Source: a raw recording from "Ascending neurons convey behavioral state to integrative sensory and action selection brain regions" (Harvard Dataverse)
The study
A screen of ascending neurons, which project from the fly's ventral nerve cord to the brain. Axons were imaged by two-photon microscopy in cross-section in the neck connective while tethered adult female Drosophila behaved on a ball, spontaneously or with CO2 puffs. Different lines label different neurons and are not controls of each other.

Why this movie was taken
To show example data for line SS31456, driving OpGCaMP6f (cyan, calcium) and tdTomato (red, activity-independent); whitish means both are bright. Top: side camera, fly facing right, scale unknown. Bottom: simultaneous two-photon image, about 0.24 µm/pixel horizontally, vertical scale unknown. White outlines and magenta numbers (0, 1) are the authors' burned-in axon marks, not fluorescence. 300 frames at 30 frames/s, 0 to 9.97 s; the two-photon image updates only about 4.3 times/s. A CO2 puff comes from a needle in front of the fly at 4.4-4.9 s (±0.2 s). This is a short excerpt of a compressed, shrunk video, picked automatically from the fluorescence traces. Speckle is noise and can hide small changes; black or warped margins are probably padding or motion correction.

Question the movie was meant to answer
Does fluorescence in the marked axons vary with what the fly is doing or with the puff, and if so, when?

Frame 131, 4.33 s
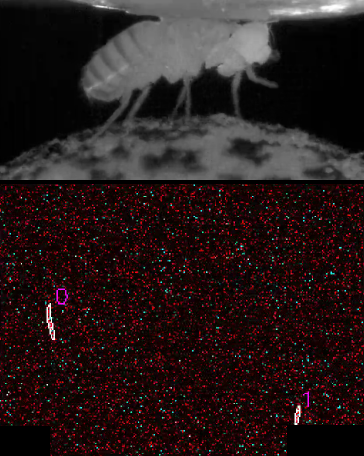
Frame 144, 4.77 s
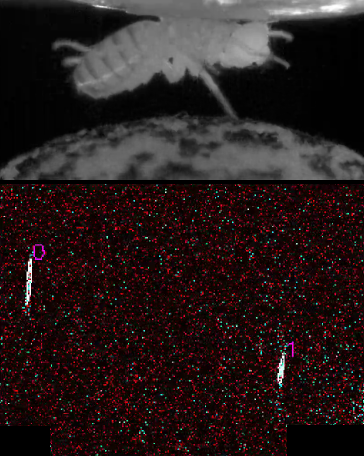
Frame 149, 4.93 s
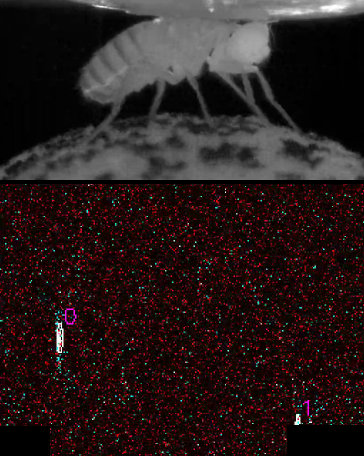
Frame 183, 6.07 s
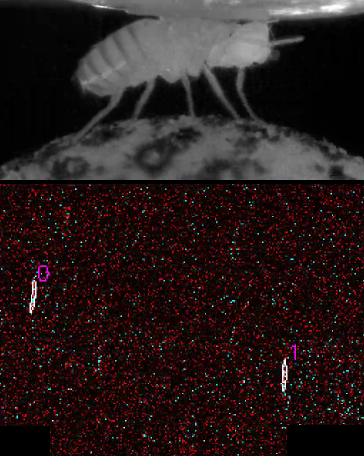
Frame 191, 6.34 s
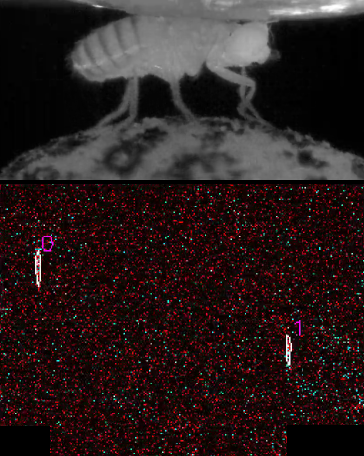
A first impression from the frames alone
Both axons probably brighten once, with the puff-time leg-throwing reaction, and not with walking, backward stepping, stopping or standing. Frames: tdTomato dominates both outlines until the image shown from 4.37 s. By 4.60 s both carry clear OpGCaMP6f, and both are back near their earlier range by about 5.8 s. Several seconds of forward walking, high foreleg reaches, backward stepping and stance gave no comparable rise. Inference: the pair may report an event (CO2 or airflow, loss of leg contact, or whole-body extension) rather than locomotor state. It is one trial with large tissue shifts.

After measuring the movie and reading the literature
Neck axons light up during puff-time leg throw
In one fly, at its one recorded gas puff, two nerve fibres running from the body to the brain brightened together as the fly threw its legs off the ball; whether the puff or the movement caused this was not tested.

The tests that decide this claim could not be run. There is no puff without a leg throw, no leg throw without a puff, and no second SS31456 recording among the movies. What follows rests on 2 of 2 axons at 1 of 1 puff in one fly.

Ascending neurons tell the fly's brain what the body is doing or feeling. In the images at 4.59-5.05 s the calcium channel inside both outlines rises to 179-204 (axon 0; other images 136 +/- 18) and 209-219 (axon 1; 152 +/- 16), without a tdTomato rise. The share of axon pixels that are red but not cyan is lower then than at any other placement of the same window, in both axons. The brightening is therefore probably a real calcium transient.

Several measurements are weaker. Axon 0 alone reaches 180 once while the fly stands (1.80 s) and its return after the event is uneven. Axon 1's cyan-only share ranks only fourth of 44. Axon 1 is clipped by the margin at 4.82 s, and bright haze beside it at 4.36 s makes its early rise doubtful. The tdTomato control is blunted by saturation and white outlines.

The behaviour is striking. The fly stands at 4.42 s; one frame later the hindlegs stretch backward and the forelegs forward; the visible legs then leave the ball and are back by 4.82 s. That it resembles an attempted take-off is my inference. Air puffs can start tethered flight, though the published dissection sacrifices flight.

The interpretation is partly supported. Fast-ball images do not look brighter than rest (15 and 9 images), so an event-linked signal fits this clip. But puff (4.4 +/- 0.2 s), throw (4.45 s) and calcium rise share one imaging interval, so the cause is open. In the one other puff movie, of different neurons, 2 of 3 axon boxes brighten with no leg throw seen, which makes a gust response a strong alternative.

Processing matters. This is a compressed, shrunken rendering, and the ten seconds were chosen from the fluorescence traces, so a peak is expected in the excerpt. That could exaggerate how unique the event looks; it would not by itself make both axons brighten with the leg throw. Tissue movement is the main remaining artefact.

The source paper already reports puff-responsive ascending neurons, and others active only with the ball removed; its Fig. 2d, which I could not see, should give this line's puff weight. A second study shows ascending neurons rising with puff-induced flight. What is left is a single example of a known kind. The deposited traces of this line could separate puff from leg throw.

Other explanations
1. Tissue-movement artefact (0.07). For: the event contains the largest tissue excursions, deformed outlines and haze at 4.36 s; red is near display saturation. Against: no red rise, similar displacement at 0.86, 3.19 and 6.22-6.45 s without an event-like rise, and brightness persisting at 5.05 s while the fly stands.

2. Noise, compression or window choice (0.03). For: axon 0 reaches 180 once while standing at 1.80 s; the window was picked automatically from fluorescence traces. Against: both axons together, several successive images, two measures.

3. Direct response to puff (0.38). Not separable: puff 4.4 +/- 0.2 s, throw 4.45 s, images every 0.23 s.

4. Leg throw or leg unloading (0.30). Not separable; no spontaneous leg throw found in this clip.

5. Both, or arousal/descending drive (0.17). Not separable.

6. Walking or ball pushing (0.05). Against: red-only share in walking vs rest is 0.139 vs 0.112 (axon 0) and 0.095 vs 0.101 (axon 1), not the drop seen at the event (0.049, 0.024). Backward stepping was not tested as a separate class; three images at 7.15-7.61 s, inferred backward from ball motion, show no rise in the first interior ratio (0.09-0.27).

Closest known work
Nearest: PMC10076225 (opened), the source study. Puff-responsive ANs (SS36112) answer CO2 and air alike and do not encode backward walking; other ANs (SS51017, SS38631) become very active in leg movements only when the ball is removed. Same: puff-time AN activity not tied to locomotion. Left as new: only that one SS31456 fly shows a bilateral rise at a puff that also evoked a leg throw, and Fig. 2d may already contain its puff weight.

PMC10274802 (opened, bioRxiv 2023): a brief air puff triggers flight and both pairs of ascending histaminergic neurons show calcium rises. Differs: legs removed, soma imaging, true flight, identified cells; nothing found here says SS31456 labels them.

PMC6197219 (opened): the imaging method; dorsal dissection is at the expense of flight-related behaviour; air puffs used to elicit walking. This reaction is not reported in the passages read.

PMC3459902 (opened): air puff starts flight in tethered flies; no ascending-neuron imaging in the passages read.

PMC11759409 (opened): driver-line resource citing 52 ascending-neuron lines; no text match to SS31456.

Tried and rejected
The first interior ratio was sensitive to white outline pixels and to white axon pixels taken as outline; its contrary values are listed under the observation. Halo brightness was noisy and fails when the outline is misfound (axon 1 at 3.89 s jumps in both channels). Axon 1's cyan-only share has an invalid value (1.0) from the image where the outline is lost in the margin, so its walking mean (0.081) is unusable; its walking red-only mean includes the same bad image. An automatic legs-off-ball detector failed to find the obvious throw in the main movie, so it is not evidence of absence elsewhere; other movies were judged from sampled frames. Haltere beating could not be established. No call budget remained for a cleaner trace or for a separate forward/backward test.

